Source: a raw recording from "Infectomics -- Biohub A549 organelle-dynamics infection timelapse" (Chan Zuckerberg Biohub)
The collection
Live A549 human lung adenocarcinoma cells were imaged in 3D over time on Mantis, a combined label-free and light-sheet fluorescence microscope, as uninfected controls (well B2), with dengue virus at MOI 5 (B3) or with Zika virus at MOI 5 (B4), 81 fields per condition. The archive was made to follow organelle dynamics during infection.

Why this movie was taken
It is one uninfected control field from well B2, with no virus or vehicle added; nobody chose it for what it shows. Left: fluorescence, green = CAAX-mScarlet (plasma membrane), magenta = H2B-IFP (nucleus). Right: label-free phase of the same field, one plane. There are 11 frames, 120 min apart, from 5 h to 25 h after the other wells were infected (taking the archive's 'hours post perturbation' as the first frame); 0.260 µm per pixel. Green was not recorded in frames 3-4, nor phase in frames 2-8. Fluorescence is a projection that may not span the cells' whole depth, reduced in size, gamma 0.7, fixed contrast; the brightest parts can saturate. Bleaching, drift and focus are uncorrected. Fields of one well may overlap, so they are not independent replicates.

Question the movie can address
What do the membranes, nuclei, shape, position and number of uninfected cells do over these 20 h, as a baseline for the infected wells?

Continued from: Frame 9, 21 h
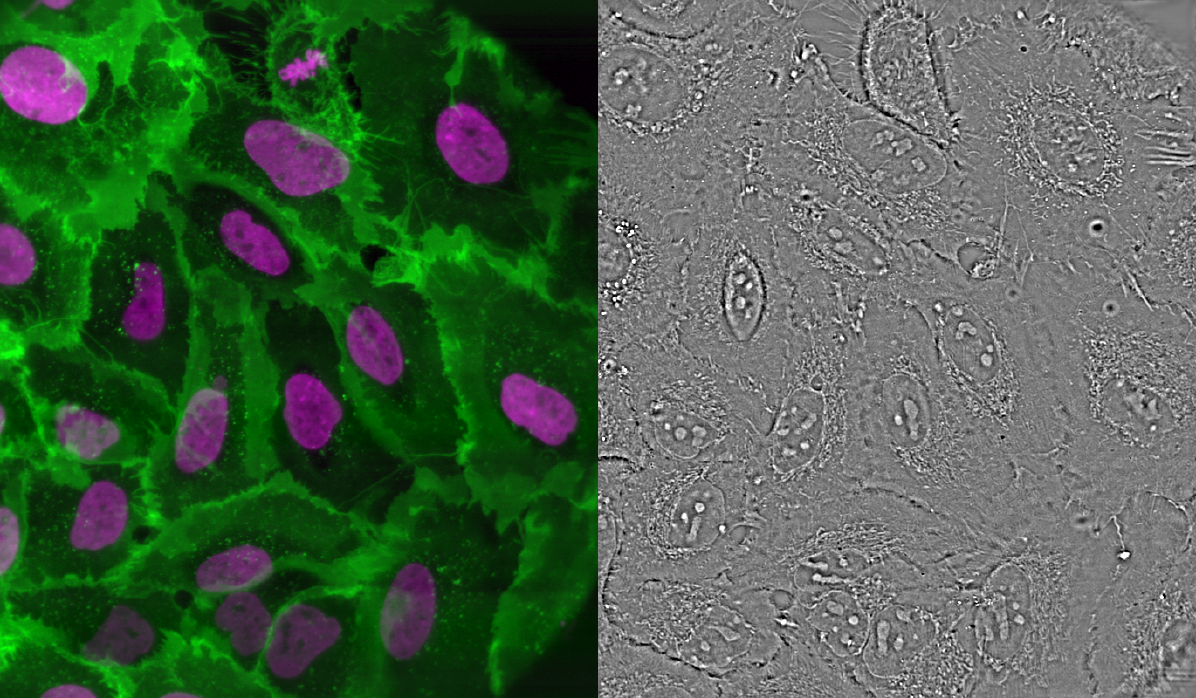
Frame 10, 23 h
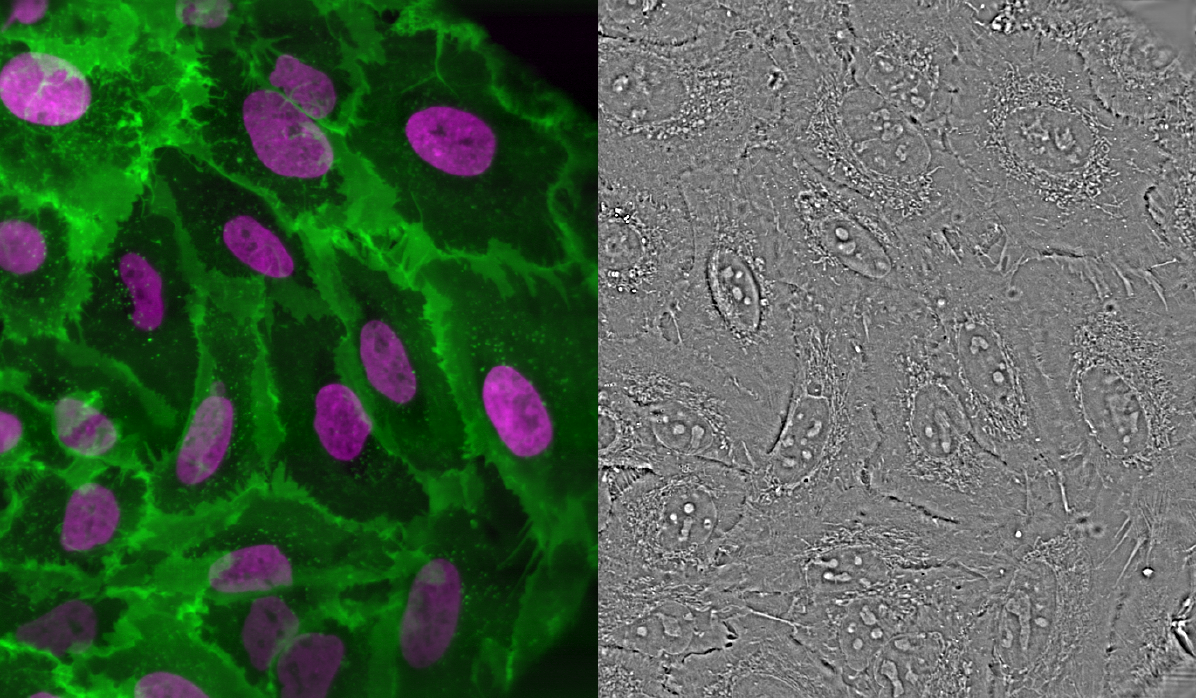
The upper mitotic cell has almost certainly completed division and begun respreading. Its condensed H2B bar is gone, and a smaller interphase nucleus, already showing nucleoli in phase, now lies against the lower neighbour. The thick outline and radiating fibres have also gone, fitting mitotic exit and readhesion within 2 h. A nucleus newly visible at the top edge is probably the sister, but it could have migrated in.

Lamellae now cover the open substrate beside this cell and the small holes in the centre and lower left, so the sheet is more continuous. Membrane-rich bands over the left nucleus leave an uncovered strip, suggesting that lamellae or folds lie across it. The upper-right nucleus has turned and looks broader, while a central nucleus has approached its neighbour, so the cells remain motile in the denser sheet.

The central H2B body still abuts its nucleus but has grown from nearly 3 µm at 13 h to about 4 µm, and stays dimmer than the nucleus, fitting a micronucleus whose chromatin has decondensed. A bleb is less likely, since the body was separate at 13 and 15 h. The sharply outlined left nucleus keeps its nucleoli, further evidence against mitosis. No death is visible.

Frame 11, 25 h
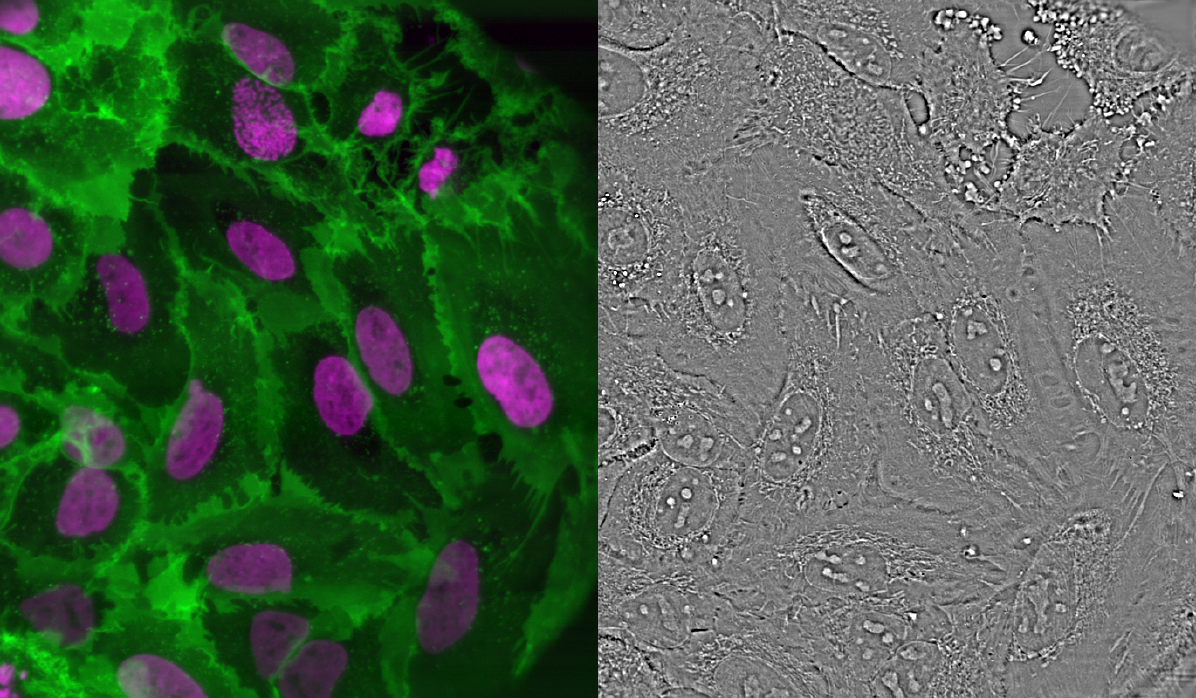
Two upper cells show successive parts of the division cycle. The upper-right cell has almost certainly divided: two compact, bright, irregular nuclei replace its broad interphase nucleus, each with roughly 35–45% of its H2B signal, in flattened cells separated by tangled membrane fibres. They fit early G1 daughters respreading while chromatin is still decondensing. Beaded edges in phase are probably blebs of that recovery; apoptosis could also produce blebs and compact chromatin, but these cells are spread and come as a matched pair. As at 15 h, division has reopened the sheet, leaving bare substrate crossed by probable retraction fibres.

The large nucleus beside the recent daughter is in prophase: H2B has resolved into condensed threads within a still-oval outline, and phase no longer shows its nucleoli. The cell remains flat, so chromosome condensation here precedes marked rounding. The smaller daughter nucleus no longer overlaps it.

The left cell's sharp phase outline has softened, while a cell above centre has acquired one with its nucleoli intact, so this thickened shape comes and goes in interphase cells. The central H2B body remains against its nucleus and is now as bright as it, so its chromatin may be more compact. Short, bright H2B bars and a speck at the lower-left corner could be condensed chromosomes of a mitotic cell or fragments. Uninfected cells thus still proliferate at 25 h.

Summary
A549 epithelial cells cover a surface by spreading lamellae and crawling. To divide, they condense chromatin, withdraw, then respread as daughters. At 5 h an incomplete monolayer of about 15 interphase nuclei left roughly 9% of the substrate open. Cells crossed the central gap by 7 h, and under 1% was open by 13 h, with spiky contacts and probably overlapping lamellae. Nuclei moved a median of about 4–14 µm per 2 h, some more than their own length, in different directions, and reshaped reversibly.

Paired nuclei point to a division at left before 9 h, two before 11 h, two or more before 15 h and one before 21 h. The large lower-right cell's compact daughters stood among fibre-crossed gaps at 15 h, joined by a chromatin bridge, and had respread by 17 h while its thread stretched between them. An upper cell was caught with condensed chromosomes at 21 h and was back in interphase at 23 h. At 25 h the upper-right cell had almost certainly divided and another nucleus was in prophase. About 22 nuclei, some cut by the field edge, were then visible.

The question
The movie answers it partly. Uninfected cells spread, migrate, remodel contacts and proliferate over these 20 h, while most membranes and nuclei look healthy (5, 13 and 21–25 h). Local gaps, retraction fibres, lobed nuclei, chromatin bridges, small extranuclear H2B bodies and beaded edges therefore occur without virus and are not infection signs by themselves. The rise in nuclei fits division, but entry and exit across the field edge prevent a growth rate. Mitosis is direct only at 21 and 25 h; other divisions are inferred from nuclear pairs. No death was seen: the small left-edge H2B bodies of 9 h gave way to a full-sized nucleus at 11 h, and those of 15 h probably did so at 17 h. The corner bodies at 25 h stay unexplained. Missing membrane images at 9–11 h and phase at 7–19 h limit interpretation, and one field cannot give a well-wide baseline or show any viral effect.

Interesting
1. Chromatin bridges appear in two divisions. At lower right, beaded H2B strands at 15 h became a thread about 25 µm long at 17 h and one ending free at 19 h; at left, two tapered nuclei with equal H2B separated from 9 h, and one trailed a thread at 13 h. The first is fairly secure, the second moderately so. Another uninfected field of this well also shows a thread joining two nuclei at 17 h and cut short by 21 h. In other human cells bridges last hours and break by actomyosin pulling (PMC7347108). Imaging every few minutes with BAF and lamin labels, with and without myosin inhibition, would test it here.

2. A round H2B body lay beside one central nucleus from 13 h and against it from 17 to 25 h, swelling from nearly 3 to about 4 µm by 23 h. It is probably a micronucleus from the preceding division, though a bleb is not excluded. Lamin and centromere staining would distinguish them. Baseline frequency matters for infection work because ruptured micronuclei can bind the DNA sensor cGAS, although one reporter study found they rarely activate its pathway (PMC10837050).

3. Division reopened the sheet at 15 and 25 h; the first gaps had mostly closed by 17 h and fully by 21 h. The association is fairly convincing. In other cells daughters respread along retraction fibres (PMC7614879); that they did here is a guess. Faster imaging with an adhesion marker, plus cutting the fibres by laser, would test it.

